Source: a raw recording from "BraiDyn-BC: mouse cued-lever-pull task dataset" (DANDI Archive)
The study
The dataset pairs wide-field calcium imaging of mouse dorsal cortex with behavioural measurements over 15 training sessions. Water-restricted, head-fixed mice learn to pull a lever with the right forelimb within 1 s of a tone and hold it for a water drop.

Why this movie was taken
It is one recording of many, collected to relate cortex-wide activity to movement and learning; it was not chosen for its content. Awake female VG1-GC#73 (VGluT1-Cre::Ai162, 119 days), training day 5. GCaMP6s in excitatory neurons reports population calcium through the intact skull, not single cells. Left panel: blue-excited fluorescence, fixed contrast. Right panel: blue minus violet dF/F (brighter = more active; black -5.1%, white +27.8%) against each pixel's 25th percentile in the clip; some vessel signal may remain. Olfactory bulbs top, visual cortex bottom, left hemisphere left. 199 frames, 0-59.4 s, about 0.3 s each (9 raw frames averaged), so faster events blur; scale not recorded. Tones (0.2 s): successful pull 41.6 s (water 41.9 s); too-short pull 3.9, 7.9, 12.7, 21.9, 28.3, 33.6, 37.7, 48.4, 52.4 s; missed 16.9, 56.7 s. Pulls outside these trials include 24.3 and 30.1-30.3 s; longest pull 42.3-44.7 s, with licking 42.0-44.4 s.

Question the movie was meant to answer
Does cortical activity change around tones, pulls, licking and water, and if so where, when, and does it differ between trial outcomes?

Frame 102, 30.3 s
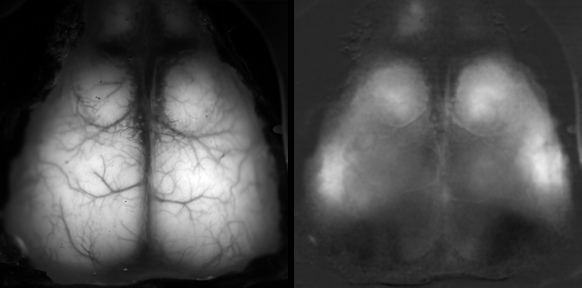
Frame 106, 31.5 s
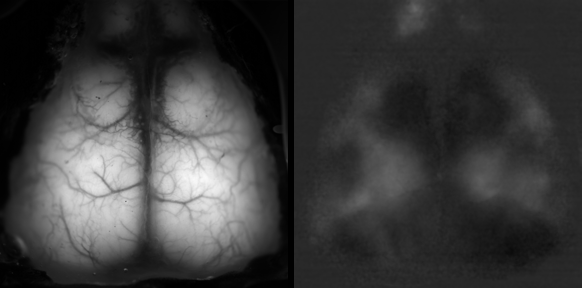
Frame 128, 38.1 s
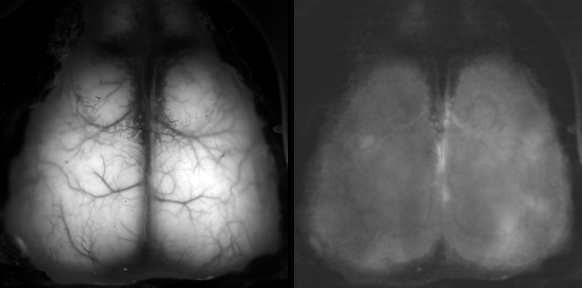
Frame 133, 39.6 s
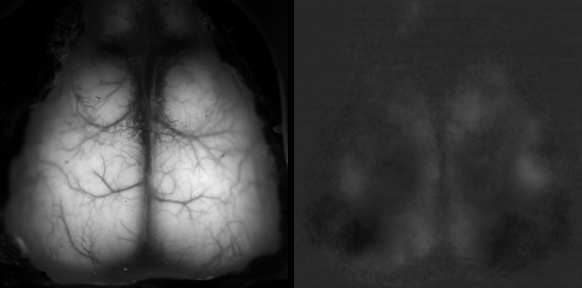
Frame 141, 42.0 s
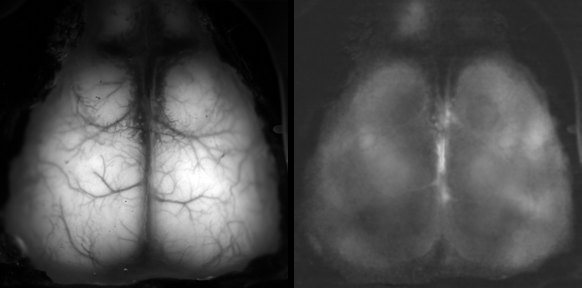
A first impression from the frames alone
Abrupt bilateral frontal-lateral bursts could be the cause of the uncued pulls, or epileptiform-like discharges, instead of a voluntary motor command. Seen in frames: the same frontal plus lateral pattern jumps within one or two frames, is near symmetric, reaches the display ceiling at 59.1 s and has roughly halved in the frontal patches one frame later. It is the largest focal signal of the clip, although the pulls are short and the 2.4 s rewarded pull does not produce it. The notes record it at all three uncued pulling episodes, and say the largest similar jump in a later session had no pull nearby. Established: brief, large, synchronous epileptiform-like events have been reported in some transgenic lines with broad GCaMP6 expression in excitatory neurons. Inference: a sudden synchronous burst could produce a forelimb jerk and facial movement that the lever registers as an uncued pull. Self-initiated movement with whisking or licking remains at least as plausible; 0.3 s binning hides whether the burst leads the pull.

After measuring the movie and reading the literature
Frontal and lateral cortex flashes at uncued pulls
In one minute of one mouse's recording, paired frontal and side areas of the cortex flashed strongly at all three uncued lever pulls and at none of 13 other pulls; whether the flash caused the pull could not be tested, and nothing measured points clearly to a seizure-like discharge.

The tests that would decide the cause could not be run: no unbinned frames, face video or LFP were available. What follows separates what is seen from what is inferred.

Seen. In one minute of one mouse, paired frontal and lateral patches lit up strongly at 24.3, 30.0-30.3 and 58.8-59.4 s. These were all three uncued pulls; none of 13 other pull onsets showed it, including the long rewarded hold (post hoc p = 0.0018). The same mouse showed no such large burst at 16 uncued pulls on days 13 and 15, and none appeared in five other movies. The bursts are not display artefacts: the unclipped, uncorrected blue signal rises equally, to about 29-34% at the last, and residual displacement is at most 0.26 px. Averaging could not create the foci, but it hides order and true duration.

Against the seizure reading. Weaker events of similar layout occur in this mouse away from pull onsets, once on one side only, and a similar pattern appears in another mouse long after its last pull. Published epileptiform events recur above 0.1 Hz, form a separate amplitude-width cluster and have no obvious behavioural manifestation apart from very rare seizures. Here there are three in 60 s, I saw no clean cluster in a small sample, and the dataset's authors report no such activity (supplement not seen). One supporting remark of the first reader fails: the large later-session jump without a pull is visual cortex.

Against my own reading. I infer a brief face or body movement, with the foci being whisker or orofacial and frontal motor cortex. The two largest bursts do coincide with the two largest brain displacements, but the third does not (rank 59), the weaker events in the clip show almost none, and across frames burst strength barely follows displacement (r = 0.23, -0.01, -0.05). Body load was ordinary and only one burst had recorded licking. The three bursts stand apart from the rest of the clip (4.2 against 2.2), and some weaker template matches are not the pattern. Left lateral foci match only loosely. The movement explanation is therefore likely, not shown.

Order is unresolved in three of three: burst and pull onset share a frame.

Nearest known work is PMC5604087; brief whisking with whole-body twitches is described in PMC13326863. What remains new is small: in this clip, uncued pulls carried a strong frontal-lateral burst while cued pulls mainly raised the limb area. The session's 30 Hz frames and face video, which the dataset describes, would test it.

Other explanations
1. Epileptiform-like discharge, incidental or driving the pull; about 10%. For: bilateral, anterolateral, over 10% dF/F, brief, three similar events standing apart in this clip, absent from 5 other movies, weak link to measured movement. Against: 3 events in 60 s (0.05 Hz) against the published >0.1 Hz; no isolated prominence-width cluster in my small sample, where the 24.3 s event overlaps ordinary peaks (f198 not scorable); similar weaker layouts, once one-sided; PMC5604087 reports no obvious behavioural manifestation except very rare generalized seizures, whereas here 3 of 3 coincide with pulls; dataset authors report no such activity. Not excluded: no LFP, 0.3 s bins.
2. Sensory response to paw or lever touching whiskers or face; about 15%. For: lateral foci resemble whisker cortex; fits bursts without displacement. Against: near bilateral symmetry and large frontal component. Overlaps with the favoured explanation.
3. Forelimb motor command alone; under 5%. The limb focus is at or below baseline when the burst begins at 30.0 and 58.8 s; at 24.3 s it was already raised and unchanged. Cued pulls mainly raise the limb area.
4. Optical artefact; under 2%.
Order: unresolved in 3 of 3. Burst and recorded pull onset share a 0.3 s frame each time, assuming frame labels mark frame starts.

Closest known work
Nearest: PMC5604087 (opened), Steinmetz 2017, epileptiform events in GCaMP6 lines. Same: large, brief, mostly bilateral, anterolateral. Differs: >0.1 Hz, distinct prominence-width cluster, LFP counterpart, mainly Emx1-Cre/Ai93; Slc17a7-Cre;Camk2a-tTA;Ai93 1/5, Slc17a7-Cre;Ai95 0/7; Ai162 not in the incidence table.
PMC12307678 (opened): source; reports no aberrant events.
PMC13326863 (opened): brief spontaneous whisking with whole-body twitches in head-fixed mice. Same: the kind of movement proposed. Differs: auditory cortex, no dorsal map.
PMC8285666 (opened): wide-field whisker-to-lick task naming wS1, wM1, wM2, tongue-jaw areas, ALM. Same: areas presumed here. Differs: evoked, left hemisphere.
PMC9671502 (opened): self-initiated lever pulls, limb cortex most informative. Differs: slow pre-movement signals; no such burst in passages read.
PMC10860602 (abstract only). PMC6608481 (not openable): title only, a lead.
Left as new: only that in this clip the pattern was strong at 3 of 3 uncued pulls and 0 of 13 others, a single-mouse, one-minute observation.

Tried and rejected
Display clipping or violet subtraction: rejected with the unsaturated left panel. Frame duplication: none. Could averaging or excerpting produce it? Averaging 9 frames cannot create paired foci that are absent from the raw frames, but it lowers and widens fast events, sets an effective floor on measured width, can merge several events and hides order. The excerpt is 60 s of a 30 min session and ends one frame after the peak of the largest event, so rate, width and the 3-of-3 count may not represent the session. The 25th-percentile baseline affects level, not the frame-to-frame jumps in absolute terms. Displacement as sole cause: larger displacement on day 13 and similar on day 15 (below the f198 value) come without bursts. Displacement leading: f196 offset +0.11 px one frame before the last burst ranks only 28th, not evidence. Phase correlation was too coarse and was replaced by a gradient fit. Template matching on difference maps also picks up fading limb activity, so not every low-amplitude match is the pattern; maps were inspected for the events cited. Three searches on wide-field work and epileptiform events or the reporter line plus others found no report of this event in Ai162.

